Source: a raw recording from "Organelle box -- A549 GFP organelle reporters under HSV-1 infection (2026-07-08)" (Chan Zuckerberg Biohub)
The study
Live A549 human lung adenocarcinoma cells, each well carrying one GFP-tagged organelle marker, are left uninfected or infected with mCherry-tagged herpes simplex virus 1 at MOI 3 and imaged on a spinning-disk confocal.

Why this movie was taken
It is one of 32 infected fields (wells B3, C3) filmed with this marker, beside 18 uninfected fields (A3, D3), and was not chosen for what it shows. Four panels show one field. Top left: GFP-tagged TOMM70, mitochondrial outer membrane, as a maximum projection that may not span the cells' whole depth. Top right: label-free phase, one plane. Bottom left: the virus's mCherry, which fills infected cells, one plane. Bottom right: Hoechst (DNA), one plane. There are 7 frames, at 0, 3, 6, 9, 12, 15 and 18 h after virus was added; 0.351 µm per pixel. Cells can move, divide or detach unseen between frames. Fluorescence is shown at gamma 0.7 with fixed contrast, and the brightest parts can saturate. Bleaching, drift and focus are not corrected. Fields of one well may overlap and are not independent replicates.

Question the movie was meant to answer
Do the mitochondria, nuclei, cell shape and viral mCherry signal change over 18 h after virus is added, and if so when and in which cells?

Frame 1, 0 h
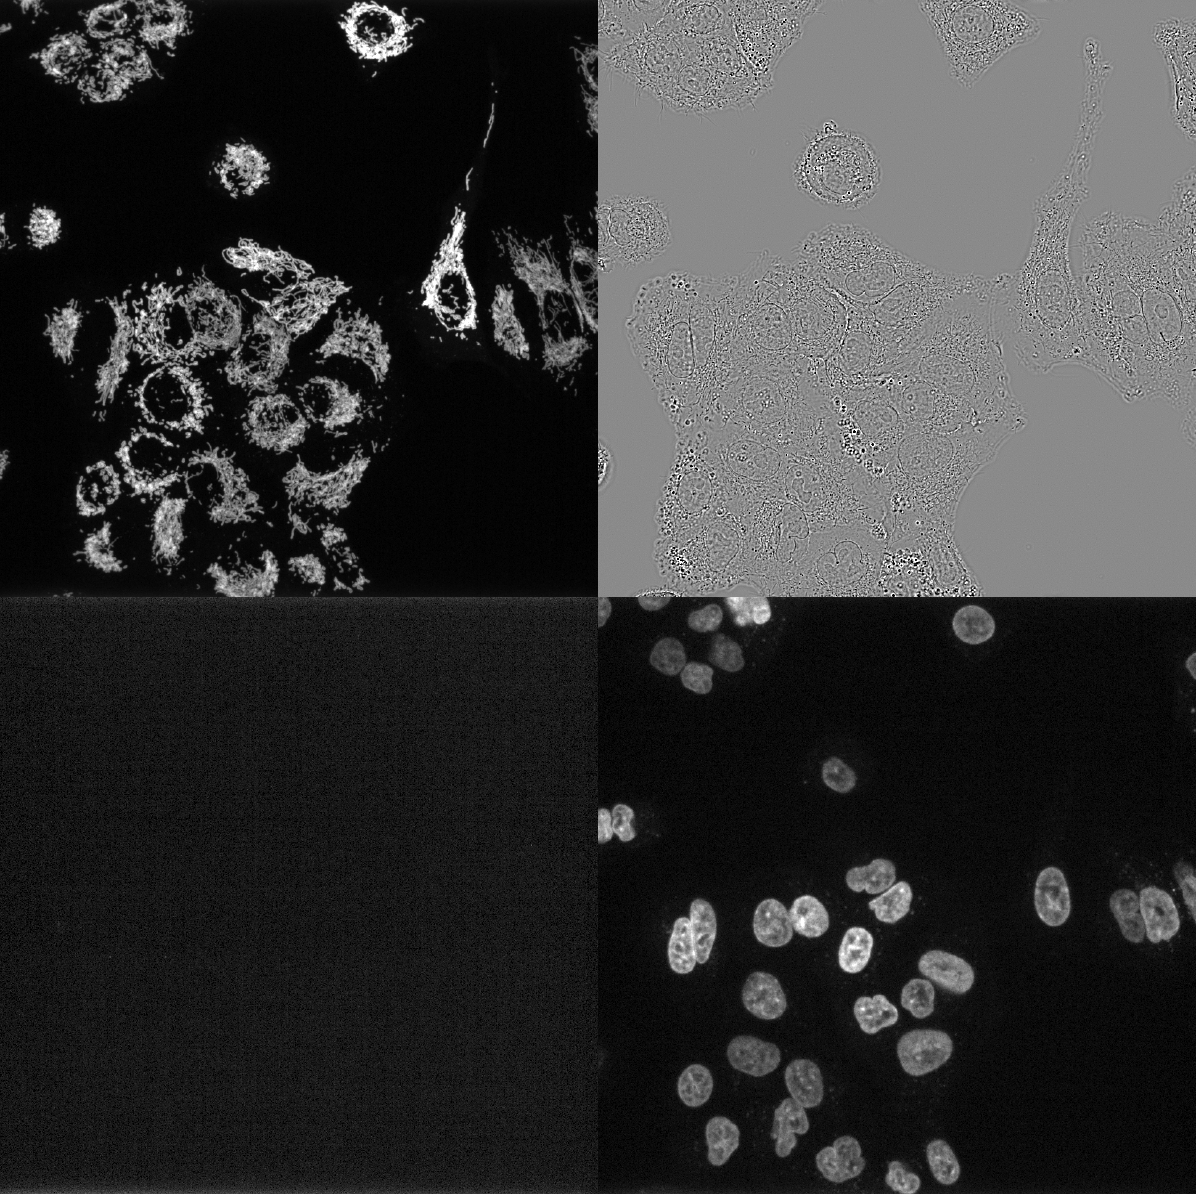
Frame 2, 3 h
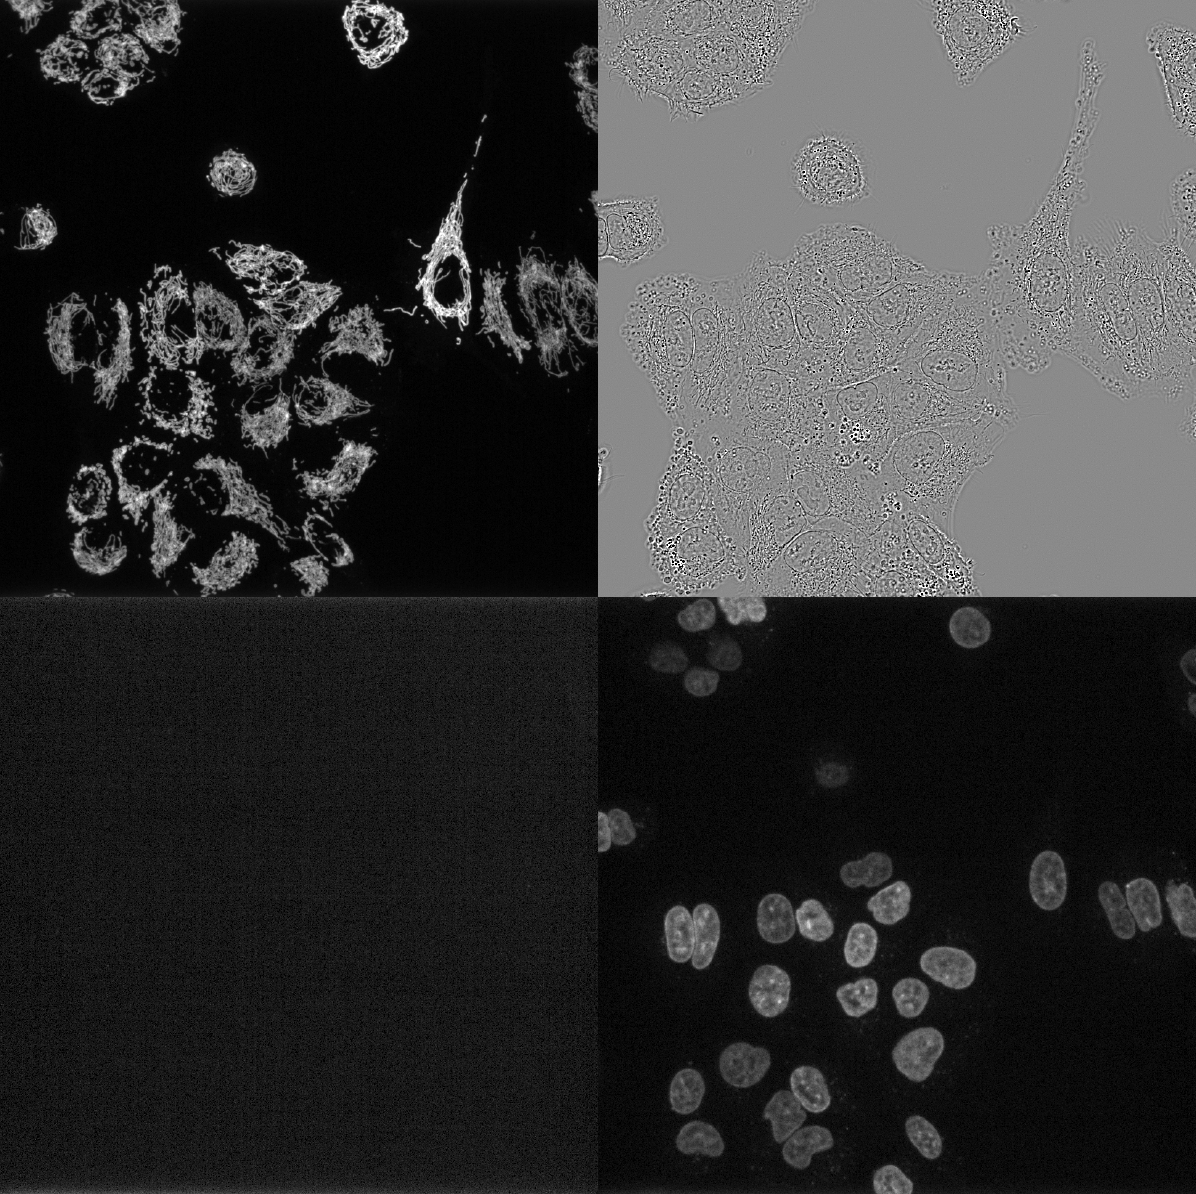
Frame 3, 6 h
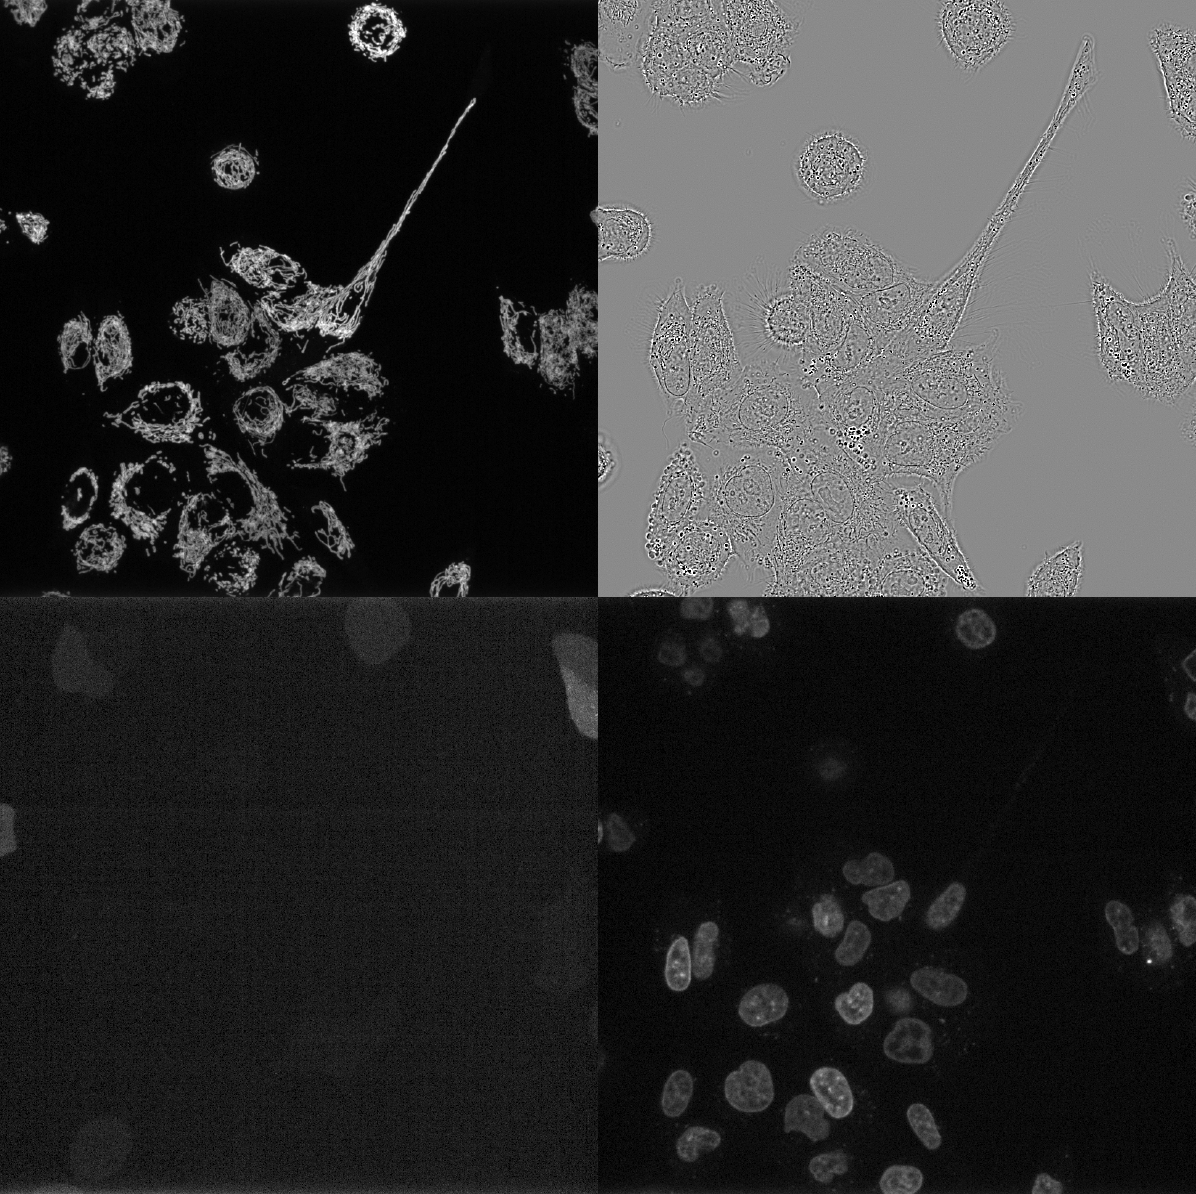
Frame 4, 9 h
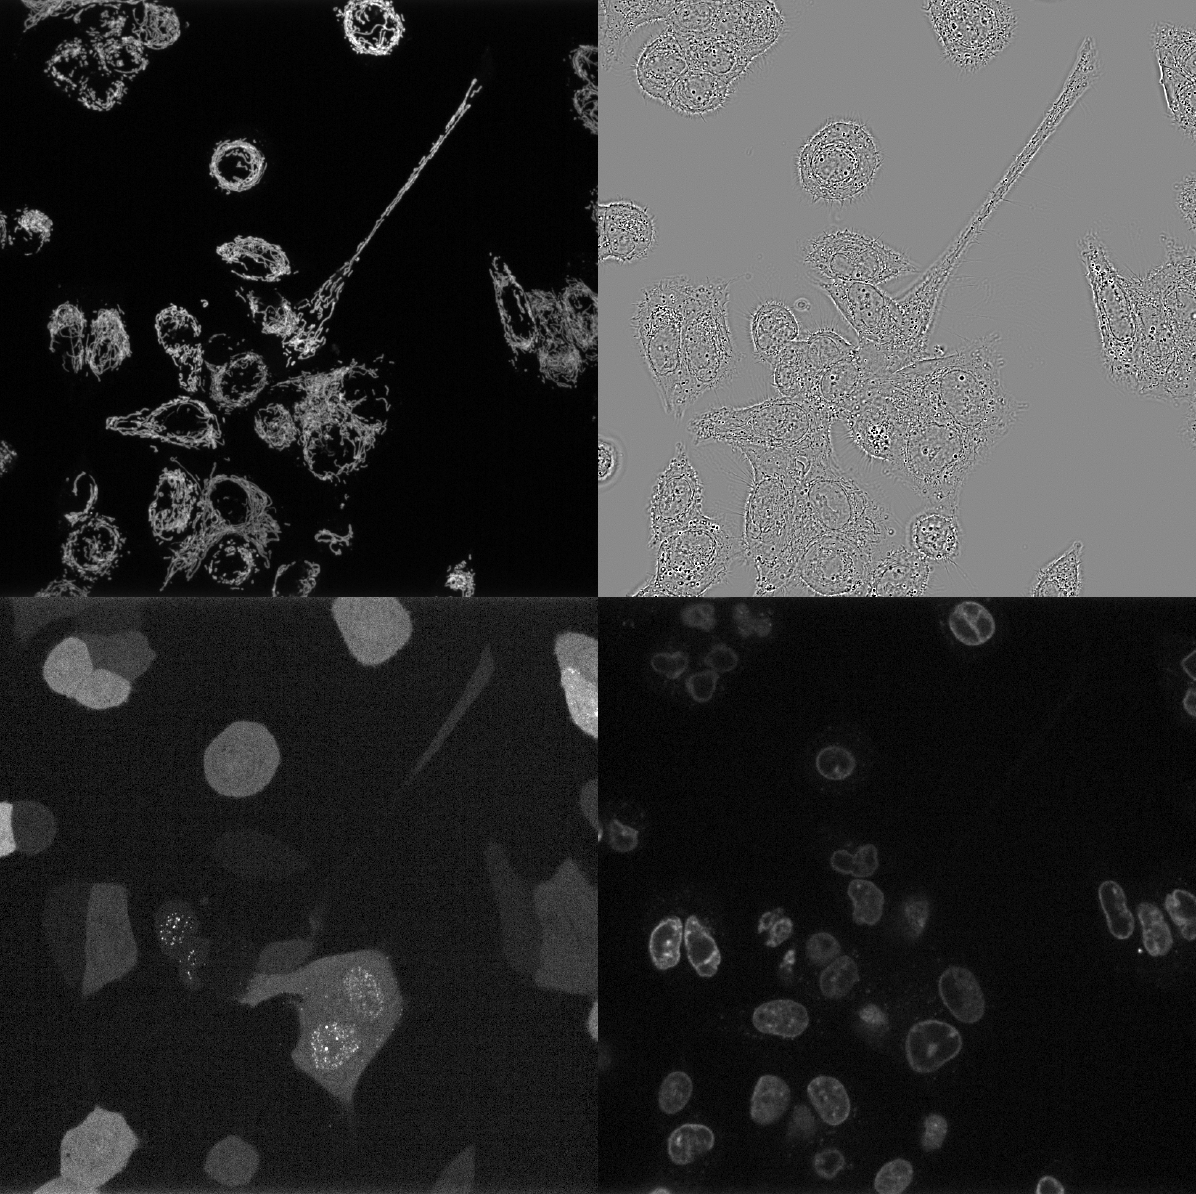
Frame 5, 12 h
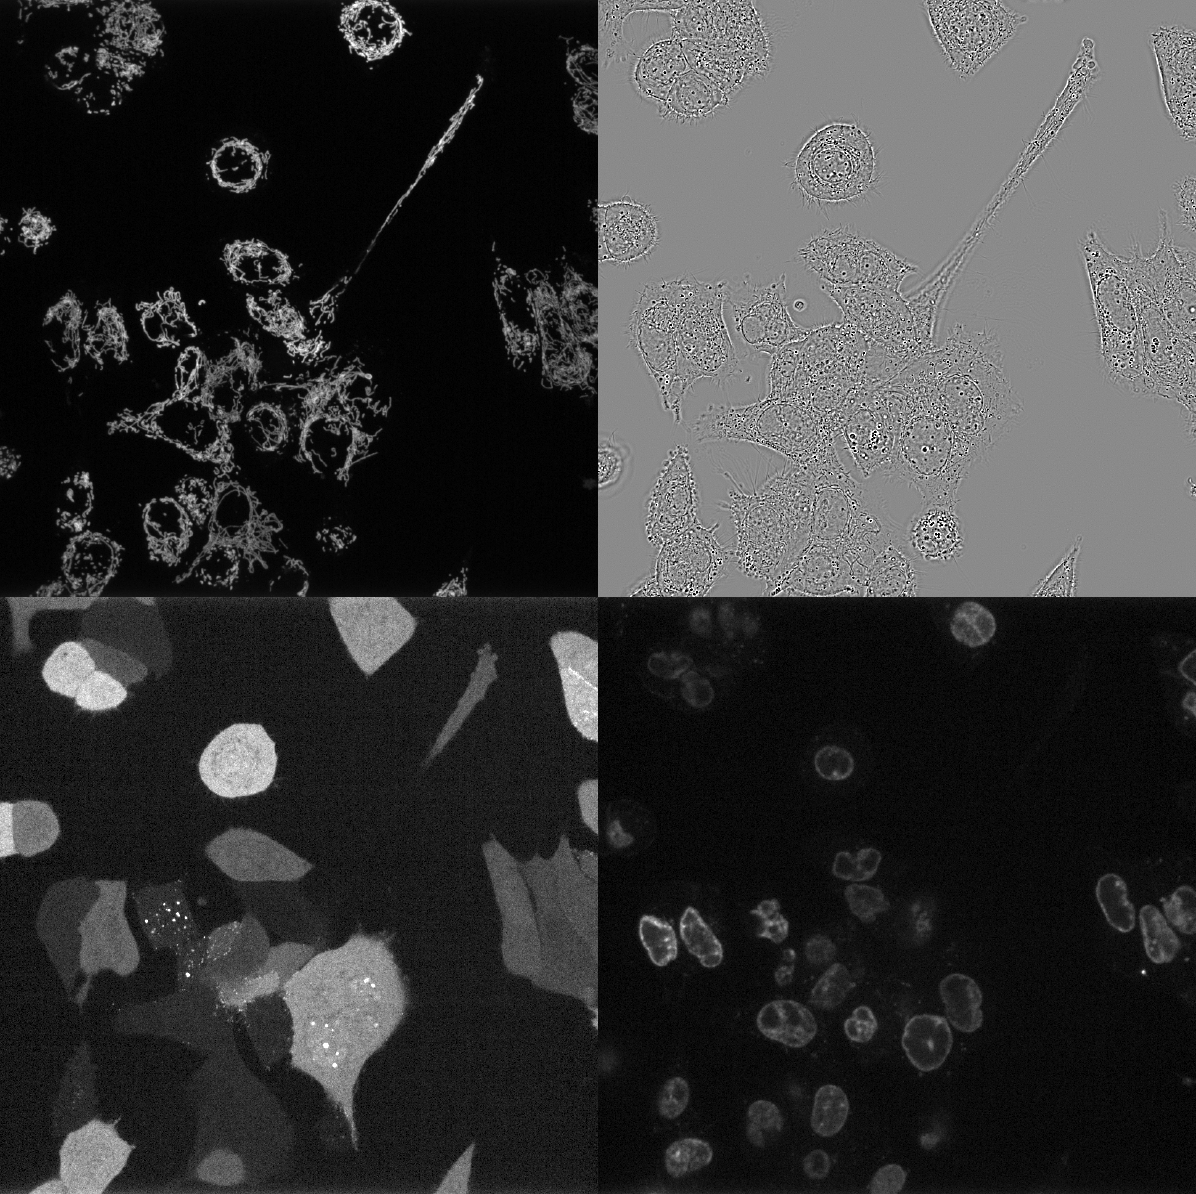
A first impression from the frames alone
Two cells with separate mitochondrial networks at 0 h appear to become one cell with touching nuclei and a shared mitochondrial ring. Seen: two nuclei lie in separate TOMM70 networks at 0 h. By 9 h they share evenly filled mCherry cytoplasm with no border, by 12 h the nuclei touch, and by 15-18 h one mitochondrial ring surrounds both. Known: HSV-1 glycoproteins can fuse cells, but wild-type strains usually form few syncytia. Inference: fusion early in expression, followed by nuclear gathering and merging of the mitochondrial networks around a common centre. The stepwise order, cytoplasm then nuclei then mitochondria, is the unusual part. Two neighbours with matched expression and an unresolved border remain possible.

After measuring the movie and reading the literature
Virus-infected lung cells appear to merge
In one pair of herpes-infected lung cells, a cell already making viral red protein appears to merge with a still-dark neighbour between 6 and 9 hours, after which their nuclei come to touch and their mitochondria end up as one ring around both.

First, the limits. This rests on one cell pair. There is no membrane marker, uninfected wells carry no mCherry, and my tracking test of nuclear approach failed to recover even the focal pair, so infected and uninfected approach rates are not compared.

Herpes simplex virus carries proteins that can fuse an infected cell with its neighbour. The first reader proposed that two cells had become one. At 0-6 h the two large nuclei sit in separate mitochondrial networks, with cell edges in phase at 3 h. At 6 h mCherry is present only in the lower cell: 10.4±0.3, against 4.0±0.4 in the upper cell and 3.7±0.2 in empty background, with the step between the nuclei. At 9 h the two read 144 and 149. Of 8 neighbouring pairs that were lit/dark at 6 h across four infected fields, only this one equalised; the other 7 stayed at 0.00-0.57. The nuclei still differ in Hoechst pattern at 9 h, fitting cells infected out of step. Mixing of cytoplasm between 6 and 9 h is the simplest account.

Some measurements go the other way. The largest nuclear approach, 32 to 22 µm, came at 3-6 h, before visible mixing, so the reader's strict order is not established. After 9 h the two sides differ by up to 28% in mCherry, perhaps from thickness in a single plane. Matching alone is not rare later: 14 of 134 pairs were within 1.1x at 12 h.

The nuclei then press together by 15-18 h, and mitochondria form one ring around both. TOMM70 is a maximum projection, so stacked networks could imitate a ring; the single-plane mCherry and Hoechst results cannot arise that way. Uninfected fields contain touching nuclei in shared mitochondria from the first frame, so the end state is not diagnostic.

Repeats are only suggestive. C3_5 shows a like sequence, but both cells were dark at 6 h and their levels later diverged. A candidate lower in the main field likewise diverged after 12 h. No other movie passed the lit/dark test.

No paper accompanies the record. The nearest is PMC10675736, HSV-1 fusion with gathered nuclei in fixed Vero cells. PMC11166935 reports nuclear clustering in live SARS-CoV-2 syncytia with mitochondria moving away, and PMC11045090 reports perinuclear mitochondria in HSV-1. What is left as new is one live sequence in A549 with mitochondria marked. Viral cause, microtubule pulling and true mitochondrial fusion are untested.

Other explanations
Two cells with matched mCherry and an unresolved border: about 0.10. For: abutting cells sometimes match (3 of 51 pairs within 1.1x at 9 h, focal included; 14 of 134 at 12 h); boxes differ by up to 28% after 9 h. A visible 18 h neighbour border gave only a shallow dip, so lack of a dip is weak. Against: 0 of 7 other lit/dark pairs equalised; nuclei press together inside one ring.
Binucleate before infection: about 0.02. For: uninfected A3_2 and D3_7 contain touching nuclei in shared mitochondria from 0 h, so the end state alone proves nothing. Against: separate networks, phase edges and mCherry on one side only at 6 h.
Cell overlap or nuclear identity swap between frames: about 0.02. Against: both nuclei sharp in one plane.
Division: <0.01; two nuclei throughout.
Separate question, whether the third cell also joined: about 0.5. For: faint out-of-focus nucleus near (300,408) at 15 h in uniform mCherry. Against: cannot be tracked at 9-12 h.

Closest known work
Nearest: PMC10675736 (passages opened): HSV-1 isolate HB94 fuses cells and 'the nuclei closely gathered on the same plane'; isolate HN19 shows only a small portion of fusion. Same: HSV-1 fusion with gathered nuclei. Differs: fixed Vero, MOI 0.01, 24 h, no mitochondria.
PMC11166935 (passages opened): live SARS-CoV-2-infected U2OS; nuclei cluster as soon as cells fuse, mitochondria move away from that zone. Differs: other virus and cell line; here mitochondria encircle the nuclei.
PMC11045090 (passages opened): HSV-1 relocates mitochondria to the perinuclear area by 8-12 h; would account for a ring without a special step.
PMC9262197 (passages opened): HSV-1 mitochondria elongate and branch; no syncytia passage matched.
PMC12499918 (passages opened): syncytial HSV-1 variants arise in Vero culture.
PMC13556964 (passages opened): review of syncytium-forming HSV-1.
PMC10374626 (opened): no match for syncytia.
Left as new: a live, single-pair sequence in A549 with a mitochondrial marker; the components are known.

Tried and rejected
Island contraction: rejected, radius steady. Background pattern: handled by subtracting 0/3 h frames; an earlier table without this had an unreliable baseline and was replaced.
Weak or failed tests: the membrane-dip profile barely sees a visible border; the axial TOMM70 profile did not separate one ring from two; pair tracking missed the focal pair.
Repeats weakened on checking: in C3_5 the matched cells (85/93 v 79/80 at 9 h) read 275 v 227 at 12 h, 462/487 v 267 at 15 h and 561/509 v 450 at 18 h; the low box lies near a cell edge. A candidate lower in the main field matched at 12 h (77-81 v 76-82), then read 291-295 v 227-252 at 15 h and 443 v 400-408 at 18 h.
Artefacts: mCherry and Hoechst are single planes, so projection cannot create the mCherry or nuclear result, and no averaging precedes them except display downsizing. TOMM70 is a maximum projection, which could stack two networks into an apparent ring; this part is weakest. The 3 h sampling hides the event itself. The pair was chosen after the fact.

